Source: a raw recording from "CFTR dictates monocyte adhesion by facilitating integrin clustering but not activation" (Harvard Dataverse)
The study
The authors ask whether and how CFTR, the channel mutated in cystic fibrosis, affects monocyte adhesion and the integrins involved. Monocytes were filmed in a flow chamber on three experiment days, with or without the chemokine CCL2 and with 0, 10 or 50 µM CFTR inhibitor.

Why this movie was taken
It is one field of many, recorded to compare monocyte behaviour under flow between conditions; it was not chosen for what it shows. Here CCL2 is present with 10 µM CFTR inhibitor (compound and timing not recorded); no addition during the movie is recorded. The paper describes a chamber coated with P-selectin and ICAM-1. Monocyte source is not recorded for this assay. Greyscale is transmitted light with DIC-like relief; nothing is labelled, so integrins cannot be seen. Single panel, 512 x 512 px, about 0.97 µm per pixel (inferred). 200 frames, 0.3 s apart, 0 to 59.7 s (every third raw frame; rate from the authors' sheets), no registration or shading correction. Flow runs right to left (inferred from motion); shear stress and time since flow began are unknown. Dark bands at top or bottom, where present, appear to be channel walls. 'Rolling' names the assay, not each cell's behaviour.

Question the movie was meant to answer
How do monocytes move or stay in place under flow with CCL2 and 10 µM CFTR inhibitor?

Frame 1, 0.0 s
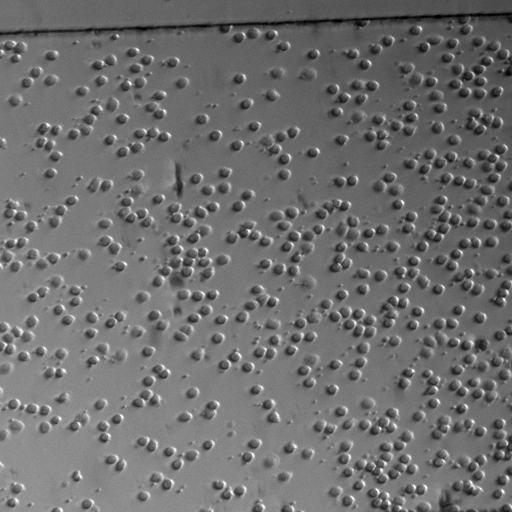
Monocytes lie scattered across a flow chamber that stands in for an inflamed vessel wall: P-selectin and ICAM-1 coat the floor, according to the paper, and the chemokine CCL2 is present. In other work, PSGL-1 on the monocyte forms brief, catch-bond tethers to P-selectin, which let the cell roll. CCL2 signals through CCR2 to switch β2 integrins such as LFA-1 to a high-affinity shape that grips ICAM-1 and arrests the cell, while α4β1 has no VCAM-1 listed here to bind. The experiment asks whether CFTR affects this step by blocking the channel with 10 µM inhibitor; neither integrins nor CFTR activity is visible.

Already, nearly 500 monocytes populate the field, more densely upstream. Most are sharply focused, so they probably lie at or near the coated floor, while scattered pale cells could be flatter, damaged or slightly out of focus. Nearly all are round, with no obvious flattening, so widespread spreading has not occurred. Many sit in pairs and small groups, perhaps because captured cells snag or slow others, though crowding alone could do this. The tiny bodies among them could be platelets or cell fragments. One frame cannot separate arrested, rolling and merely settled cells; displacement over the next seconds will.

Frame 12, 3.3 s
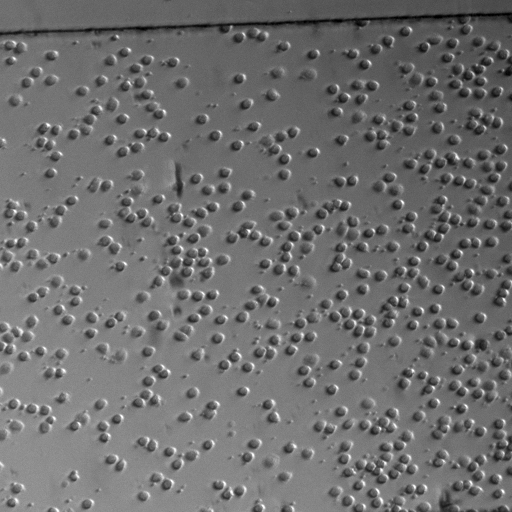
Most of these monocytes are holding against the flow: more than nine in ten keep their place and their neighbours over 3.3 s, and so do the pale ones, which are therefore not in the stream. A small minority travel downstream while staying in focus, including single cells beside the upper channel wall and in the lower middle of the field. Most of them cover about half to one cell diameter, and one nearer the inlet covers almost two, so roughly 2 to 7 µm/s. That slow creep suits selectin rolling, in which PSGL-1 bonds form at the front and break at the rear, because a cell that loses its hold goes far faster. One in the upper left is gone from its neighbour's side by 0.6 s, leaving a faint streak downstream. Another, near the downstream edge below mid-field, slips about 20 µm in 0.3 s around 2 s and is gone by 2.7 s.

The stationary cells could be held by β2 integrin on ICAM-1, as CCL2 would promote, or by long-lived P-selectin tethers; three seconds cannot separate these. So 10 µM inhibitor does not prevent holding, though its effect size needs the other conditions.

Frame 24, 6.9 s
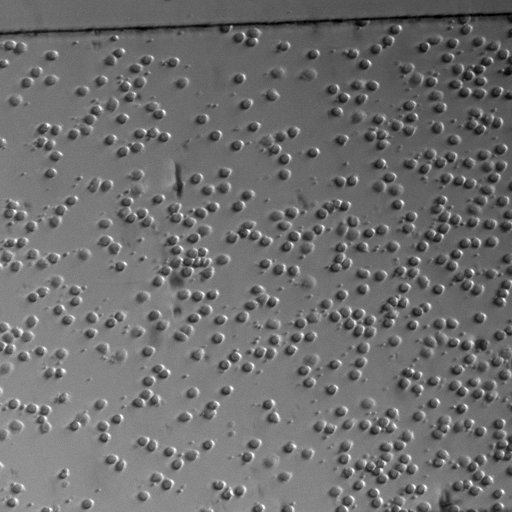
The monocytes remain split between a large holding majority and a small mobile minority, which suggests different bond lifetimes under the same flow. Over another 3.6 s most keep their places, while scattered single cells creep downstream, commonly by about one cell diameter and up to about 16 µm, or roughly 3 to 4 µm/s. That pace still fits P-selectin rolling, although without visible rotation or receptors it could also be repeated slipping of a weakly tethered cell.

Right of the centre, the fastest earlier creeper closes on a stationary neighbour without pushing it, so the held cell's bonds outlast that contact. Upstream, one monocyte slides past a small group of held cells, covers about 65 µm in under 2 s, and by 5.1 s has come almost to rest on open floor: its bonds probably failed and re-formed. In a mid-field group, another that had crept about 15 µm since the start reaches its held neighbours and vanishes between 5.1 and 5.4 s, while they stay. It was a rolling cell that lost its last tethers, not an arrested one. The holding cells show no clear spreading, so stable LFA-1 binding remains possible but unproven.

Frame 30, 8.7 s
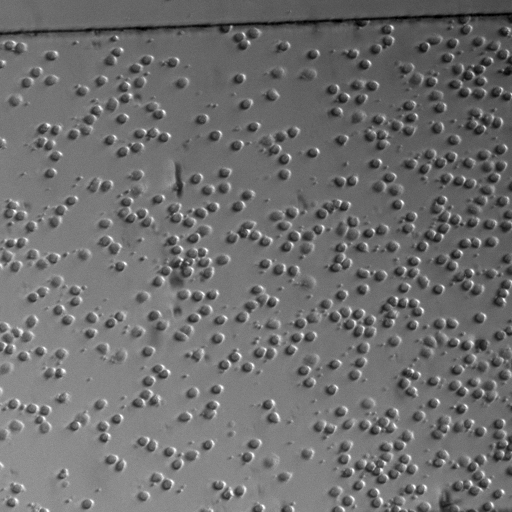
The monocytes are exchanging with the stream while most hold: bonds keep failing on individual cells and forming on others. In the lower middle of the field, a round monocyte that had kept its place since the start is gone within 0.3 s, at about 7.5 s, with no slow creep beforehand, while its close upstream neighbour stays. No matching cell appears in the open floor just downstream, so it was probably swept off at stream speed after its last few tethers broke: seven seconds of holding need not mean firm arrest.

Conversely, at about 7.8 s one sharp cell appears at the upstream edge just below the upper wall and then creeps, so it was probably slowed out of the flow. Right of the centre, the fast creeper works its way around the held neighbour it had reached and by 8.7 s lies against the next group downstream, forming an arc with it. Elsewhere creeping continues: the cell beside the upper wall and another in the lower middle advance about 7 to 10 µm in 1.8 s, roughly 4 to 5 µm/s. Similar speeds over successive intervals support selectin-type rolling, though slipping is not excluded.

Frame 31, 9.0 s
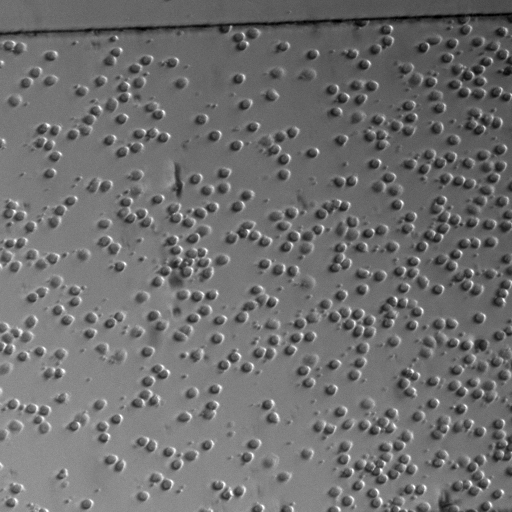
Almost every monocyte keeps its hold over this 0.3 s, but the fast creeper that had just joined the arc-shaped group right of the centre is changing state. Crisp and round at 8.7 s, it turns pale and soft-edged between frames, while the held cells it touches stay sharp and in place. The contrast depends on refractive index and focus, so the cell has either lost optical density or moved out of the focal plane. Lifting away on its last tethers just before release could do this, and fits a cell that has been rolling on few bonds for 9 s; membrane rupture, leaving a ghost still held at the surface, could too. If it vanishes, detachment is likelier; if it stays pale in place, rupture is.

Its contact with the held group has therefore not secured it. The creeping cell in the lower middle edges on only slightly, consistent with continued slow rolling or slipping.

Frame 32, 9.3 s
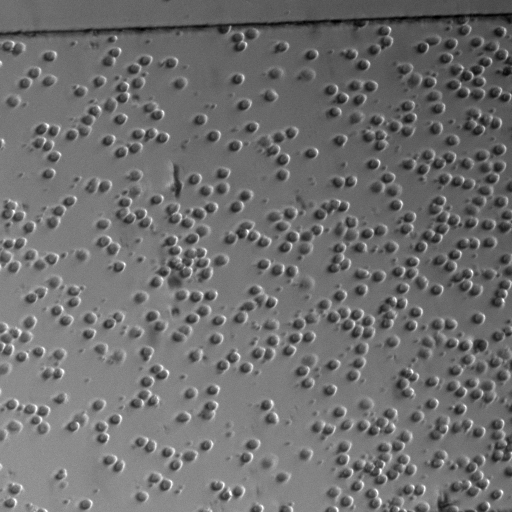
The monocyte that turned pale at 9.0 s has now let go: its place in the arc-shaped group is empty, while the held cells on either side stay. Pale first and absent 0.3 s later fits a cell lifting off the floor as its last tethers fail, then being swept away. A ruptured cell torn loose is still possible but less likely. This cell had rolled about 40 µm at roughly 5 µm/s before touching the group, so its loss ends a rolling episode rather than an arrest: few, fluctuating P-selectin bonds carried it, and contact with held neighbours did not convert them into firm β2 integrin adhesion within the half second or so that it touched them. The neighbours' grip again shows that bond strength differs from cell to cell under similar local flow.

Elsewhere the cells show no clear movement: they shift about 1 µm together with fixed marks on the floor, so this is image drift, not rolling.

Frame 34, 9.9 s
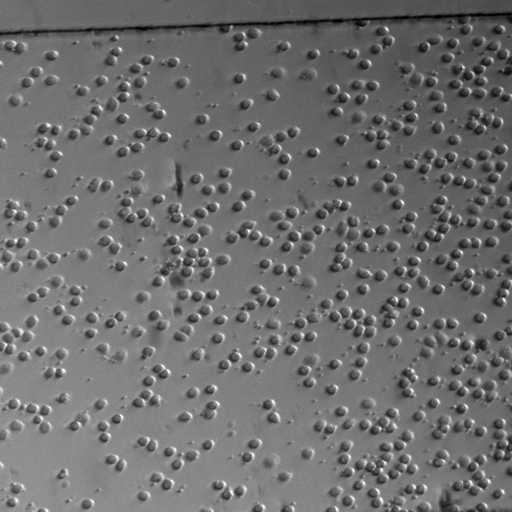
Almost every monocyte keeps its hold on the floor through this 0.6 s, and I see no clear new detachment or capture, so the losses just before were scattered bond failures rather than the start of a wider release. Two cells keep creeping: measured against the held cells, the one beside the upper wall and the one in the lower middle each move about 3 to 5 µm downstream, roughly 5 to 8 µm/s. This is somewhat faster than before, though the interval is too short to prove acceleration; uneven selectin bond turnover would make such rolling fluctuate.

The cells have not changed shape together: their crisper rings and the many newly visible small bodies appear at once, so the focal plane moved. Those bodies probably lie at a different height, perhaps on the floor. Broad, pale monocytes stay low in contrast after refocusing, which weakly favours flattened or low-density cells, but damage remains possible.

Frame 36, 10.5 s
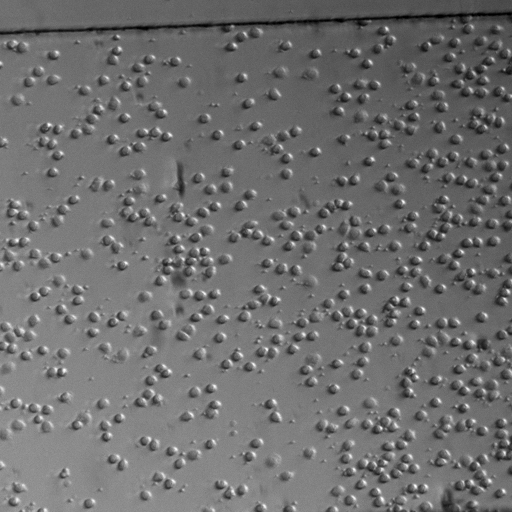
Most monocytes still hold, but one shows stop-and-go motion, as expected when a few short-lived bonds carry the load. In the trio just below the upper wall, the lowest cell, probably the creeping one followed earlier, stays under its neighbour until 10.2 s, then is about 11 µm downstream 0.3 s later, averaging nearly 40 µm/s. Its two companions keep their places. Probably its last tethers broke and it slipped or rolled free of its neighbour; the step's end is not yet seen, so recapture cannot be claimed.

In the upper left, another creeper that had crossed about 34 µm and come to lie beneath a held cell vanishes between 9.9 and 10.2 s, while the held cell stays. It probably detached completely, so being stalled beside a neighbour is again not arrest. Right of centre, above mid-field, a monocyte that had earlier slipped and slowed moves about 6 µm downstream relative to held cells in 0.6 s, near 10 µm/s, faster than most earlier creepers. P-selectin bonds could explain these behaviours; I see no new capture and no transition to integrin arrest. The shared change in cell relief is refocusing, not spreading.

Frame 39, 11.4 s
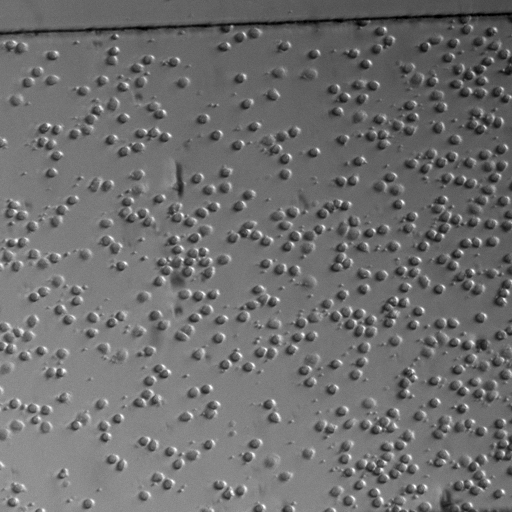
The stop-and-go monocyte beneath the upper wall is back at rolling pace. After covering about 10 µm in 0.3 s, it advances only about 6 µm over the next 0.9 s relative to held cells, near 7 µm/s. It therefore probably re-engaged P-selectin before entering the faster stream: new bonds are braking it, but have not stopped it. This makes brief slip and recapture more likely than detachment.

The monocyte upstream of centre, above mid-field, keeps travelling at a similar rate, about 9 µm in 0.9 s. The lower-middle creeper moves roughly 3 µm, closing on a held neighbour. Rolling cells thus differ in speed, as expected if each carries few, fluctuating bonds, though local flow may contribute.

The great majority hold, with no clear loss or capture. None of the movers visibly arrests, so a rolling-to-integrin-arrest transition remains unseen. The cells' shared ring-like appearance is refocusing, not spreading.

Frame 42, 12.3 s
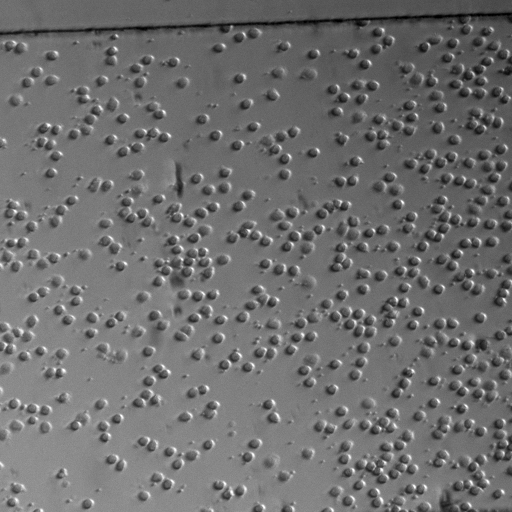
One monocyte has let go, travelled with the near-floor stream and come back to rest at the surface, a complete release-and-recapture sequence from a held position. Upstream of the diagonal chain in the upper left, the held cell that a creeper had lain against until 10.2 s turns pale as it starts to move, covers nearly 30 µm in the next 0.3 s (roughly 90 µm/s), then slows abruptly. By 12.3 s it is sharp again beside a held cell, about 45 µm from its start and displaced slightly across the flow. Its last bonds probably failed, and new P-selectin tethers, perhaps helped by contact with the neighbour, caught it. Motion blur may add to its paleness, and the stop is too brief to show integrin arrest.

The sequence supports reading the 9.0 s paling as detachment, and its stream speed is some twenty times the usual creep, so creeping cells must be braked by bonds. Near the upper wall, further upstream, the cell that arrived earlier creeps on by about 4 µm; I see no new capture. Most monocytes hold, while the upper-wall creeper continues at about 5 µm/s, so fast slips and slow rolling coexist under the same flow.

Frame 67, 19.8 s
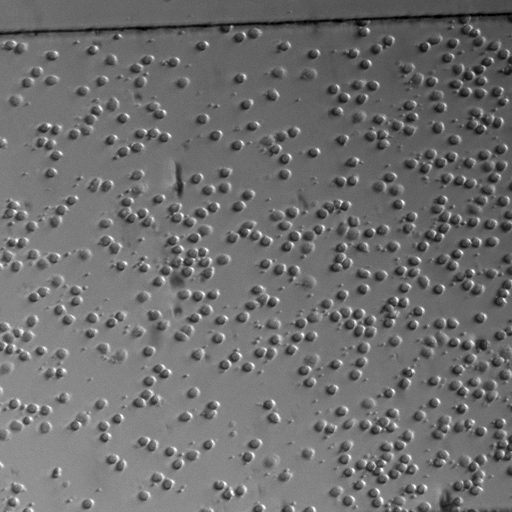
The flow itself weakens during this interval, so the mobile monocytes now face less load. Between about 17.1 and 18.9 s, tiny bodies well apart brake together; one goes from a smear moving near 80 µm/s to a sharp body drifting at about 10 µm/s. Passing stream material also becomes rare, which cell-by-cell bonding cannot explain. Over roughly the same seconds most creepers slow or stop: one below the wall upstream, which had kept about 3 µm/s, stands still from about 17 s, and several in the lower field follow. The upper-wall creeper advances about 16 µm, averaging near 2 µm/s, and one in the upper left leaves its neighbour.

Two monocytes had already halted by 14.7 s, before that braking was visible. One, from the downstream edge of the central cluster, moves about 10 µm by 13.5 s, then holds beside tiny bodies; the other is the earlier slipping cell above mid-field. CCL2-activated LFA-1 on ICAM-1 could do this, but so could snagging, durable selectin tethers or an early fall in flow.

Holding was still reversible: the cell recaptured at 12.3 s is gone by 12.9 s, the lower-middle creeper leaves its held neighbour at about 14 s, and a cell near the lower upstream corner breaks away after 16.5 s. No general spreading follows.

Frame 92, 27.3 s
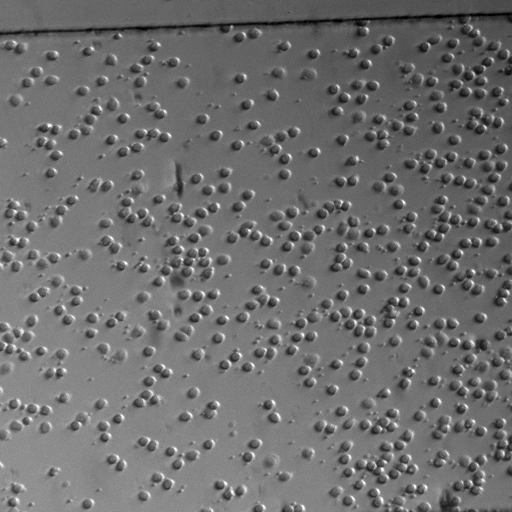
Most monocytes keep their hold for another 7.5 s, but they are now tested by a much weaker flow. Tiny free bodies near the floor drift at only about 5 to 12 µm/s, against tens of µm/s before 17 s, so lasting attachment says less about bond strength. The monocyte that stopped just downstream of the central cluster is still beside its tiny bodies, about 12.5 s after it halted. CCL2-activated LFA-1 on ICAM-1, long-lived P-selectin bonds or snagging would all look the same.

The upper-wall creeper has sped up again, about 46 µm further downstream, averaging near 6 µm/s against 2 µm/s before. Its slowing was therefore a pause, not progress towards arrest. At this pace it keeps up with the drifting bodies, so it could be almost free, nudged along the floor, rather than braked by P-selectin. Other mobile cells advance only about 3 to 5 µm. Above mid-field, a monocyte enters from the upstream edge at about 26.5 s and by 27.3 s is sliding against a held cell, still moving rather than captured. With 10 µM inhibitor, holding and slow movement still coexist, and no cell clearly spreads.

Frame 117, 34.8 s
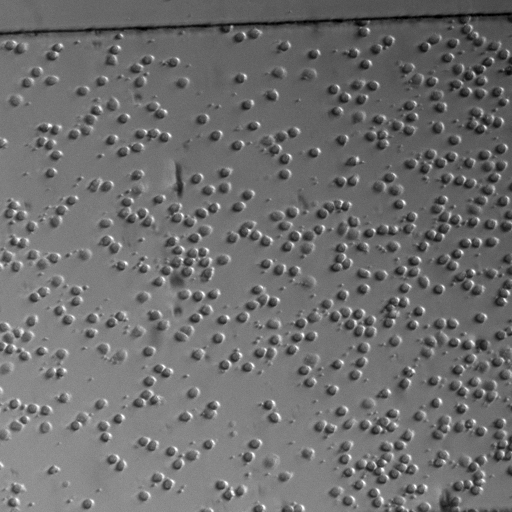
Most monocytes keep their hold for another 7.5 s under the weak flow, while the few mobile ones move past them. Below the upper wall, two cells in the downstream part of the field advance about 38 and 31 µm, averaging roughly 5 and 4 µm/s. One is the creeper followed earlier. Both now lie beside held neighbours, where contact could help slow them, but their stay is too short to call arrest.

The monocyte that entered from upstream at about 26.5 s travels roughly 100 µm in this interval, near 14 µm/s, and slides past or over a succession of held cells. It passes one of them around 33.6 s and is about 14 µm further downstream 1.2 s later. The held cells stay put, so their attachment outlasts collisions; the newcomer moves as fast as the bodies drifting near the floor, so it probably has few bonds or none. It ends against a pair of held cells right of centre.

The cell that halted downstream of the central cluster has now stayed about 20 s. Durable adhesion, possibly LFA-1 on ICAM-1, remains possible, though little flow is pulling on it. I see no clear loss from the held population and no spreading.

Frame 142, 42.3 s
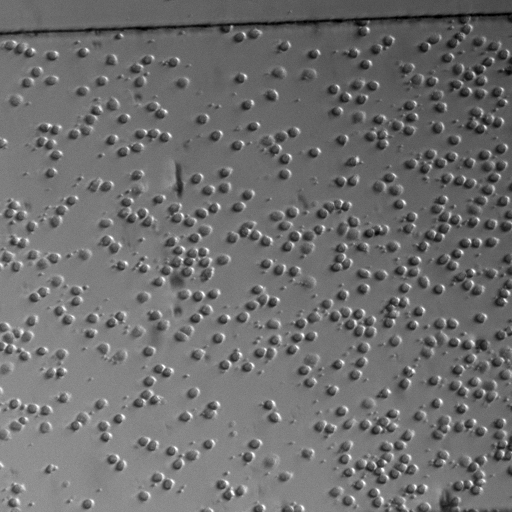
The two mobile monocytes below the upper wall, in the downstream part of the field, have broken away from the held neighbours they were touching at 34.8 s. They advance about 27 and 31 µm in 7.5 s, near 4 µm/s, much as before, and the leader now lies beside another held pair. Contact therefore did not arrest them. Turnover of P-selectin bonds would explain this, but in so weak a flow a barely attached cell might also drift at this pace.

Right of centre, just above mid-field, the monocyte that had travelled in from upstream climbs over the nearer cell of a held pair and wedges between the two by about 36 s. It advances about 14 µm and then stays, while the pair keeps its place. Its stop is at an obstacle, so some apparent arrest is crowding rather than integrin binding.

The cell that halted downstream of the central cluster is still there after about 27 s, with durable adhesion and weak load both able to explain it. Nearly all others hold, with no clear loss and no spreading.

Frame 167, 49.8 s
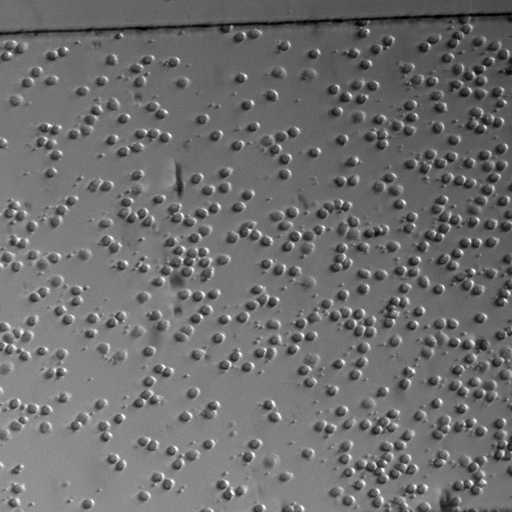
Nearly all the monocytes keep their hold for another 7.5 s, and the two mobile cells below the upper wall come to rest beside held ones. The leader slides around the held pair it had reached, leaving both in place, and stops just beyond it, near the downstream edge, after about 23 µm. The follower advances about 19 µm and from 47.7 s stands pressed against another stationary cell. Contact earlier slowed these cells without holding them; this time the follower may simply be braced by its neighbour, and new adhesion is equally possible. Two seconds of rest do not establish arrest.

Near the lower downstream corner, a small, lumpy body tumbles about 32 µm at roughly 4 µm/s. It is smaller than the neighbouring monocytes and carries tiny bodies on it: it could be a shrunken monocyte with attached platelets, which in other work bind monocytes through P-selectin–PSGL-1, or only a clump of fragments.

The newcomer wedged right of centre stays in place, so its obstruction persists. The cell halted downstream of the central cluster remains after about 35 s, yet without spreading, and under little flow, so LFA-1 arrest is not shown.

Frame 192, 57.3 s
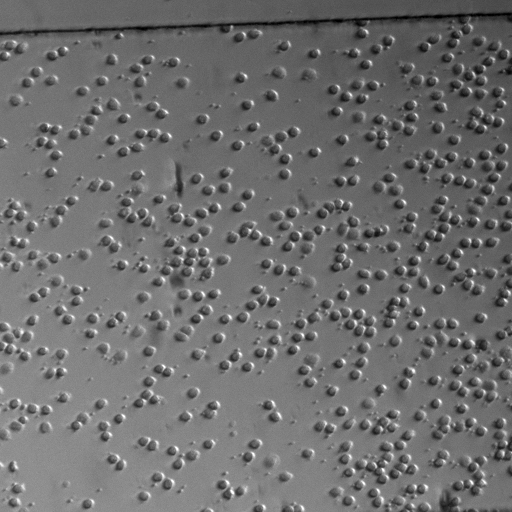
The monocytes have become almost immobile: nearly every cell keeps its place for 7.5 s, and the last movers have slowed or stayed at rest. The two cells below the upper wall move at most about 2 µm, one pressed against a held neighbour and the other just beyond a held pair, against about 20 µm each in the previous interval. The small lumpy body in the lower downstream corner advances only about 5 µm and changes orientation, as if it pivots on a remaining bond.

A further fall in flow is not the likely reason: tiny bodies elsewhere still drift near the floor at about 5 to 20 µm/s, as they did earlier. New bonds, including CCL2-activated LFA-1 on ICAM-1, could hold these cells, and at least the one pressed against a neighbour may simply be blocked. An earlier slowdown proved to be only a pause, so arrest is unproven.

The cell halted downstream of the central cluster has held for over 40 s, still round, though mostly under the weak flow. I see no clear loss, capture or spreading.

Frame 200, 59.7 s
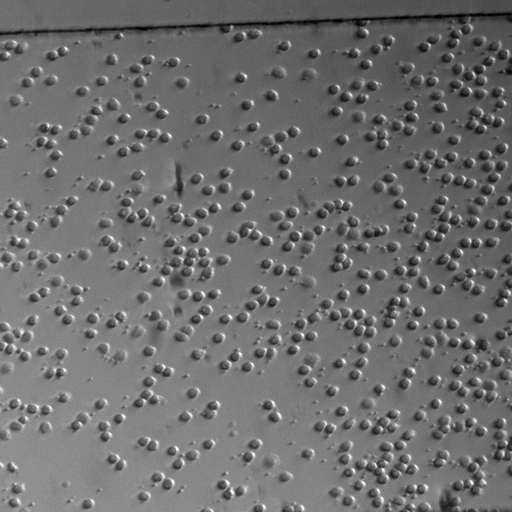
The monocytes end the movie almost wholly held: over these 2.4 s nearly every cell keeps its place and neighbours, and I see no convincing loss, capture or spreading. The small lumpy body in the lower downstream corner shifts by only about 1 µm, too little to separate slow creep from rocking on a tether. Tiny bodies near the floor still drift at about 5 to 15 µm/s, so some flow remains, but far less than in the first 17 s, and it pulls only lightly on the held cells.

The cell that halted downstream of the central cluster has held for about 45 s and stays round. LFA-1 on ICAM-1 remains plausible, but durable selectin tethers, snagging or too little force are not excluded.

Over the minute, with CCL2 and 10 µM inhibitor, about nine in ten monocytes held, a few moved at several micrometres per second, and nearly all releases came before the flow weakened. Whether CFTR inhibition changed that balance needs fields at 0 and 50 µM, compared at the same flow.

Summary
Monocytes under flow are held by adhesion bonds that load and break. In other work, PSGL-1 on P-selectin supports rolling, and chemokine-activated LFA-1 on ICAM-1 supports arrest. Here nearly 500 monocytes were already near the floor at 0.0 s, and about nine in ten kept their places to 59.7 s without clear spreading. For the first 17 s a small minority crept downstream, typically at 2 to 7 µm/s, with pauses and slips that suit few, fluctuating bonds, while released cells travelled at up to about 90 µm/s. Some creepers vanished within 0.3 s (by 5.4, 9.3 and 10.2 s); of the cells that had held, one was lost at 7.5 s and another released near 11.7 s, was caught beside a held cell, and was gone by 12.9 s. Between about 17 and 19 s the flow itself fell: separate tiny bodies braked together to about 10 µm/s and stream traffic nearly ceased. Most creepers stopped at about that time. One cell had halted by 14.7 s and stayed about 45 s. Afterwards only a few cells moved, at about 4 to 14 µm/s, and the last came to rest beside held cells or slowed by about 52 s.

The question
Partly answered. With CCL2 and 10 µM inhibitor, most monocytes hold for the minute: the 0.0, 34.8 and 59.7 s frames share most of their cell pattern. A few roll or slip, and attachment is sometimes reversible (0.6 to 17 s). Thus 10 µM inhibitor does not abolish holding or rolling-like motion. However, only the first 17 s test adhesion against a brisk flow; later holding, and later creep at the pace of drifting bodies, say little about bond strength. The movie cannot show which receptors hold the cells, whether CFTR was effectively blocked, or whether the inhibitor changed adhesion. Shear is unknown, and most cells were attached before recording, so arrest itself was rarely seen. This field may not represent its condition: in field 4 of the same condition, with stream traffic throughout, only about seven in ten cells stayed in place over 3 s, against more than nine in ten here. Comparison with 0 and 50 µM needs matched flow.

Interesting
First, contact with held monocytes does not reliably stop moving ones: some touched held cells and were then lost (8.7 to 9.3 s and by 10.2 s) or slipped past (27 to 34 s), whereas one wedged between two held cells right of centre from about 36 s. Neighbours may therefore act as obstacles that mimic arrest. I am fairly sure of the behaviour, less of its cause. Comparing stopping near and far from neighbours at several densities, with LFA-1 blockade, would test it.

Second, tiny bodies accompany some monocytes, and a small lumpy body carrying several tumbled through the lower downstream corner (42.3 to 49.8 s). They could be platelets adding P-selectin bridges, or just fragments. Confidence in identity is low; CD41 and CD14 labelling, then platelet depletion, would test it.

Third, the creepers' slowing around 15 to 18 s coincides with the fall in flow, so a count of arrested cells over the whole minute would mix adhesion with loss of force. I am confident that near-floor flow fell, but not of why. Tracer beads, stepped shear and active-LFA-1 antibodies would separate firm adhesion from weak load.

